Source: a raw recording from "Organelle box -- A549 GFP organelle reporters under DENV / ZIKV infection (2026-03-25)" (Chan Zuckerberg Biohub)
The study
Live human lung adenocarcinoma cells (A549), each well carrying one GFP-tagged organelle marker, were imaged in 3D every 6 h on a spinning-disk confocal in two uninfected wells, one Dengue-infected well and one Zika-infected well.

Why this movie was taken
It is one of 18 uninfected control fields with this marker (wells A1 and B1; this one is B1), for comparison with 9 Dengue and 9 Zika fields. It was not chosen for what it shows and may be uneventful. Left: GFP-tagged NPM1, a nucleolus marker, as a maximum projection that may not span the cells' whole depth; gamma 0.7, reduced in size, brightest parts can saturate. Right: label-free phase, reconstructed from brightfield, one plane. Both panels show one field, in grey, 0.353 µm per pixel. There are only 4 frames, at 0, 6, 12 and 18 h after the first, so cells can move, divide or detach unseen between them. Contrast is fixed; bleaching, drift and focus are not corrected. Fields of one well may overlap and are not independent replicates.

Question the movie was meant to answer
Without virus, what do the NPM1 signal, its distribution and the cells look like over 18 h, and does anything change between frames?

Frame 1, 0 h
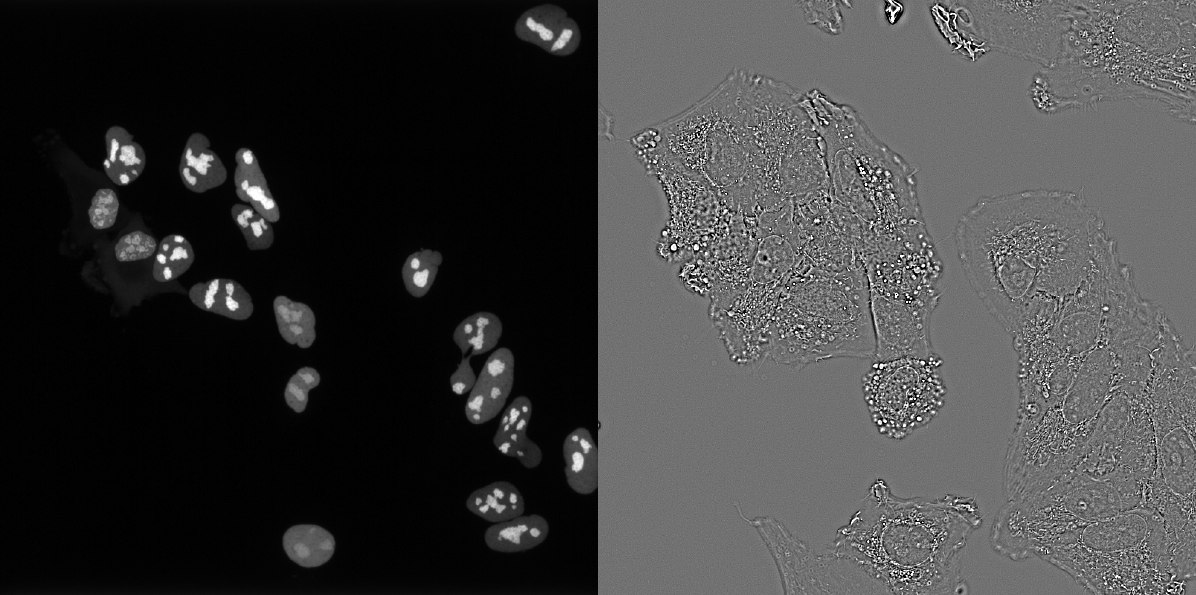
These A549 cells are running ribosome production, and tagged NPM1 shows where most of its late steps take place. NPM1 is known to form pentamers that condense with ribosomal RNA and proteins into the nucleolus's outer granular component (PMC5827731), where ribosomal subunits mature. The pool exchanges with the nucleoplasm, so its partitioning responds to rRNA synthesis, stress and the cell cycle. Dengue and Zika wells may shift that balance; this uninfected well shows how far it varies without virus.

The cells form spread islands with a few more isolated neighbours. In most of the roughly 20 nuclei, NPM1 fills a few large, irregular nucleoli at about five to seven times the nucleoplasmic level, consistent with active rRNA synthesis. The population is already mixed. Two adjacent small nuclei in the left island (about 120 µm² each) hold many weakly enriched, partly ring-like bodies, and each sits in its own faintly NPM1-positive cytoplasm. Two separate cells make a binucleate cell unlikely; they are probably recent daughters still rebuilding nucleoli and reimporting NPM1, although stress is possible. Three other nuclei, two at that island's lower end and one in an isolated cell below, have nucleoli only about twice as bright as a nucleoplasm that is itself brighter than usual. Their total NPM1 is not raised, so excess reporter explains this poorly; at least two belong to granule-rich cells, one of them rounded, so stress or lower rRNA output is plausible. In the right island, one nucleus is joined to a smaller NPM1-containing body by thin strands and another carries a small bleb, so nuclear shape defects exist without virus.

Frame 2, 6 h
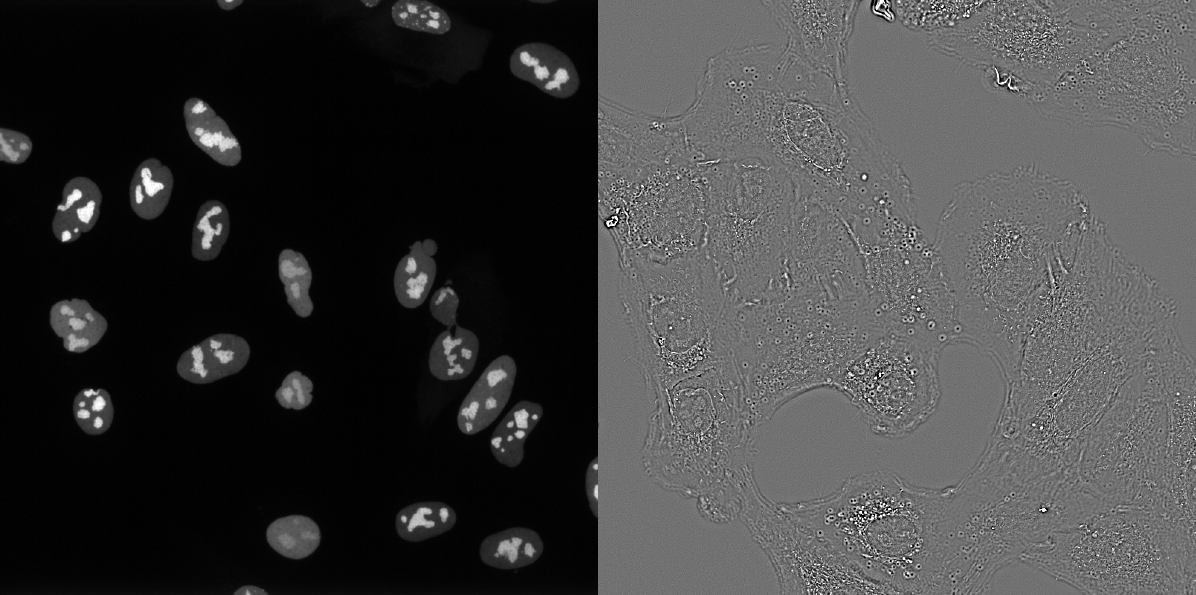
The left island appears to have finished rebuilding two nucleolar sets. Matching the other nuclei by their nucleolar patterns leaves two probable successors to the ring-bodied pair, one now at the field edge and one lower in the island. Both hold a few larger nucleoli about three times brighter than their nucleoplasm, the cytoplasmic NPM1 is gone, and the nucleus fully in view has roughly doubled in area, to about 270 µm². Reimport of NPM1, fusion of small bodies and nuclear expansion after mitosis would explain this. At the top edge, a nucleus with many small nucleoli, with part of a second beside it, sits in faint cytoplasmic NPM1, perhaps at a similar stage.

The three weakly enriched nuclei keep their contrast, yet the rounded granule-rich cell has spread and joined its neighbours. This weakens acute stress and favours a lasting difference in rRNA output or NPM1 assembly. Most other nuclei keep large, bright nucleoli as the islands flatten and meet.

In the right island, a small body is again joined to a larger nucleus by thin strands, but NPM1 has now dimmed in both parts while a faint pool has appeared in the surrounding cytoplasm. Their combined nuclear NPM1 matches that of the 0 h pair, so this is probably the same cell, and its main nucleus keeps well-formed nucleoli. A leak through a ruptured envelope would fit, as ruptures are known in misshapen nuclei of other cancer lines (PMC7529418); incomplete reimport after an unseen division remains possible. In a neighbour, the small bleb present at 0 h has become more prominent.

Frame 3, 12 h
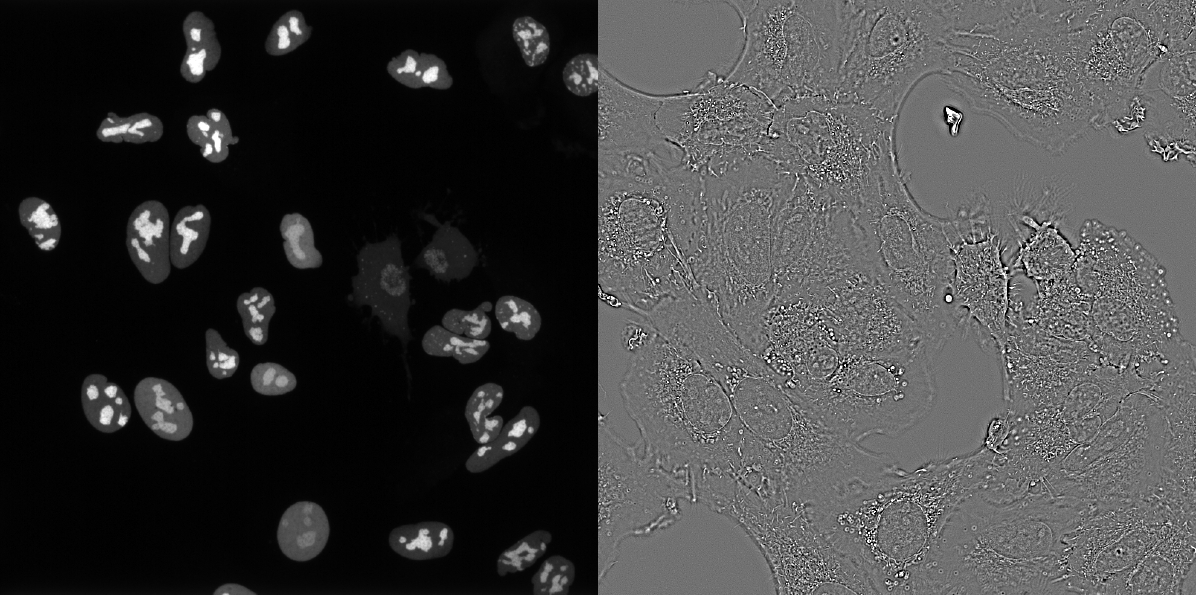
A cell in the right island has probably just divided. Two adjacent, compact cells, not present in this form at 6 h, have small nuclei (about 55 and 80 µm²) with faint internal bodies only about one and a half times the nucleoplasm, and NPM1 fills their cytoplasm at the highest level seen so far; phase shows thin fibres around their edges, as left by cells that round up. Mitotic CDK1 is known to shut down rRNA synthesis (PMC4449194) as nucleoli disassemble, so this pair is probably early G1 daughters beginning to reimport NPM1 and respread. Mitosis itself fell between frames, and paired stressed, retracting cells remain possible. Near the upper right corner, two nuclei with many small bodies and much fainter cytoplasmic NPM1 look like a second pair, further along; they could be the pair glimpsed at the top edge or newer daughters.

In the left island, two smaller nuclei with well-formed nucleoli now lie near where one large nucleus sat, possibly daughters further into recovery still. The round-nucleolus nucleus at the island's lower end has enlarged from about 170 to 250 µm², consistent with interphase growth.

The weakly enriched nuclei keep about twofold contrast or less, even as one becomes smoother and rounder and the isolated one grows by about a third, so the state is compatible with growth. The brightest nucleus of the upper left island, smooth-edged at 6 h, is now probably the lobed and blebbed one, so abnormal shape can develop within hours. In the right island the necked form is no longer seen; two nuclei lie pressed together there, one with a bleb, but whether they are its two parts is unclear.

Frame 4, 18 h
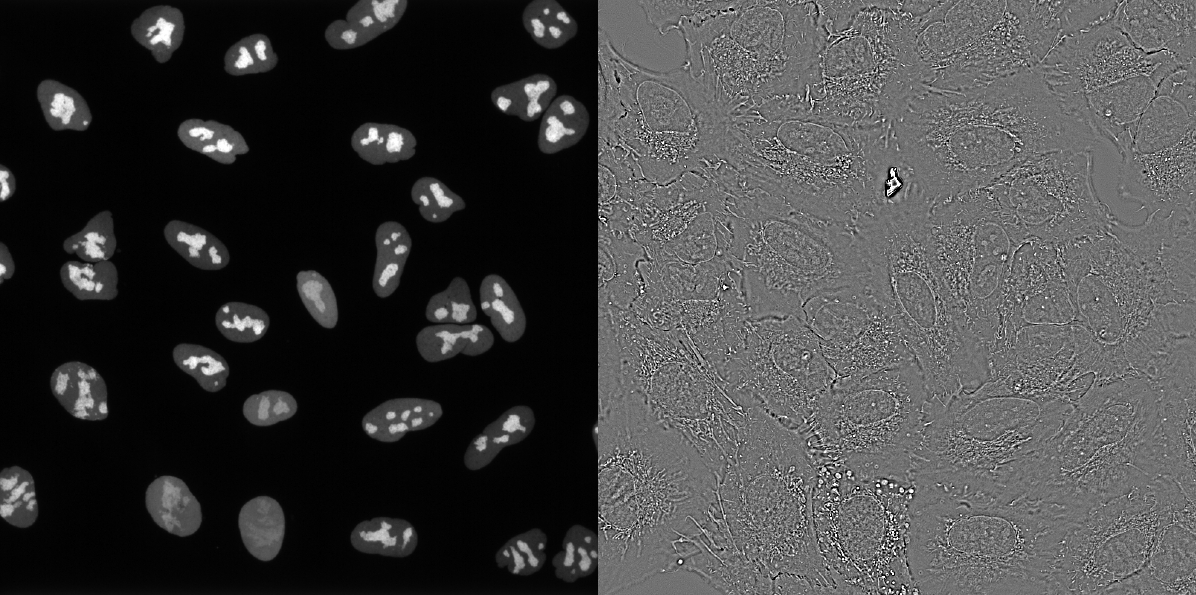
The compact pair in the right island has rebuilt its nucleoli, which strengthens the reading that they were early G1 daughters. The pressed-together nuclei beside them and their neighbour keep their arrangement, leaving two nuclei as the probable successors. Both hold several bodies five to six times brighter than the nucleoplasm, their area has reached roughly 180 and 240 µm², cytoplasmic NPM1 has fallen to background, and the cells have spread. Resumed rRNA synthesis and NPM1 reimport would explain this within 6 h. Near the upper right corner, two neighbouring nuclei that held many small bodies now probably hold fewer, larger nucleoli and have cleared their cytoplasm, consistent with fusion and finished reimport. Spreading and migration have almost closed the gaps between islands.

The weakly enriched nuclei no longer look uniformly stable. In the isolated granule-rich cell, already the weakest, NPM1 contrast has fallen further and its compact nucleoli have given way to faint, irregular bands, while total nuclear NPM1 has not dropped. NPM1 has therefore redistributed rather than been lost. NPM1 is known to move into the nucleoplasm under many stresses (PMC5133708), so stress or falling rRNA output regains weight; since this nucleus has grown, approaching mitosis is also possible. Its cytoplasm holds many large vesicles, but it was granule-rich from the start, so they do not mark the change. A neighbour also has weak nucleoli, but it lay across the field edge before, so no change can be claimed, while two others keep theirs. Lobed and closely apposed nuclei persist, so these features and variable NPM1 partitioning occur without virus.

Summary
NPM1 is known to condense with rRNA and ribosomal proteins in the nucleolus's granular component (PMC5827731), disperse at mitosis and return as rRNA synthesis resumes. Here most A549 nuclei kept a few large nucleoli, typically five to seven times brighter than the nucleoplasm, consistent with steady ribosome production in growing cells. At 0 h, two adjacent cells held small ring-like bodies with faint cytoplasmic NPM1; by 6 h their probable successors had larger nucleoli and clear cytoplasm. At 12 h a compact pair in the right island had small, dim nuclei and NPM1 throughout the cytoplasm; by 18 h the probable successors had well-formed nucleoli, larger nuclei and spread cells. A fainter pair at the upper right matured over the same interval. These sequences fit mitotic exit, although no mitosis was captured and identities across 6 h are inferred. Nuclei in the field rose from about 20 to just over 30, through probable division plus entry from outside, and the islands nearly merged. A weakly partitioned minority persisted, and its weakest member lost further nucleolar contrast by 18 h.

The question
Partly answered. Without virus, NPM1 stays concentrated in a few irregular nucleoli in most nuclei of all four frames, with no overall drift in that contrast, while the cells spread, migrate and become more crowded. Changes occur in individual cells. Small-bodied nuclei with cytoplasmic NPM1 give way to mature nucleoli, one weak nucleus becomes more uniform at 18 h, and one necked nucleus gains a faint cytoplasmic pool at 6 h. Compact or ring-bodied pairs with cytoplasmic NPM1 also appear in two other uninfected fields, one from each well. Cytoplasmic or diffuse NPM1 is therefore not by itself a sign of infection. Six-hour gaps prevent secure tracking; projection and uncorrected bleaching or focus limit intensity comparisons, and the 6 h phase image is softer. Saturation is slight. One field cannot give normal frequencies or show how virus differs.

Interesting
1. A few nuclei keep bright nucleoplasm but weak nucleoli, about twofold or less (all frames). Their nucleoplasm is about one and a half times the usual level, yet their total NPM1 is not raised, so reporter level explains this poorly; reduced rRNA output, stress or altered NPM1 assembly would fit better. The pattern is clear, the cause uncertain. Nascent-RNA labelling with 5-ethynyluridine, endogenous NPM1 staining and a second nucleolar marker would test it.

2. In the isolated granule-rich cell, the nucleus grows by about a third between 6 and 12 h, then loses nucleolar contrast without losing NPM1 (18 h). Nucleolar stress, known to release NPM1 into the nucleoplasm (PMC5133708), or early mitotic entry could explain this; I have moderate confidence in the change and low confidence in any link to the vesicles, which were present throughout. Imaging every 10 minutes with lysosome, lipid-droplet, DNA and p53 or death reporters would separate them.

3. A right-island nucleus with a necked small body (0 and 6 h) gains faint cytoplasmic NPM1 at 6 h while both nuclear parts dim. A leak through a ruptured envelope is an attractive guess, incomplete reimport after division the alternative; the signal is clear, its cause is not. Blebs and close apposition nearby suggest that chromosome missegregation or lamina weakness is common here. DNA, lamin and nuclear-import reporters with 3D tracking every few minutes would show whether the envelope breaks and whether the small body contains chromatin.

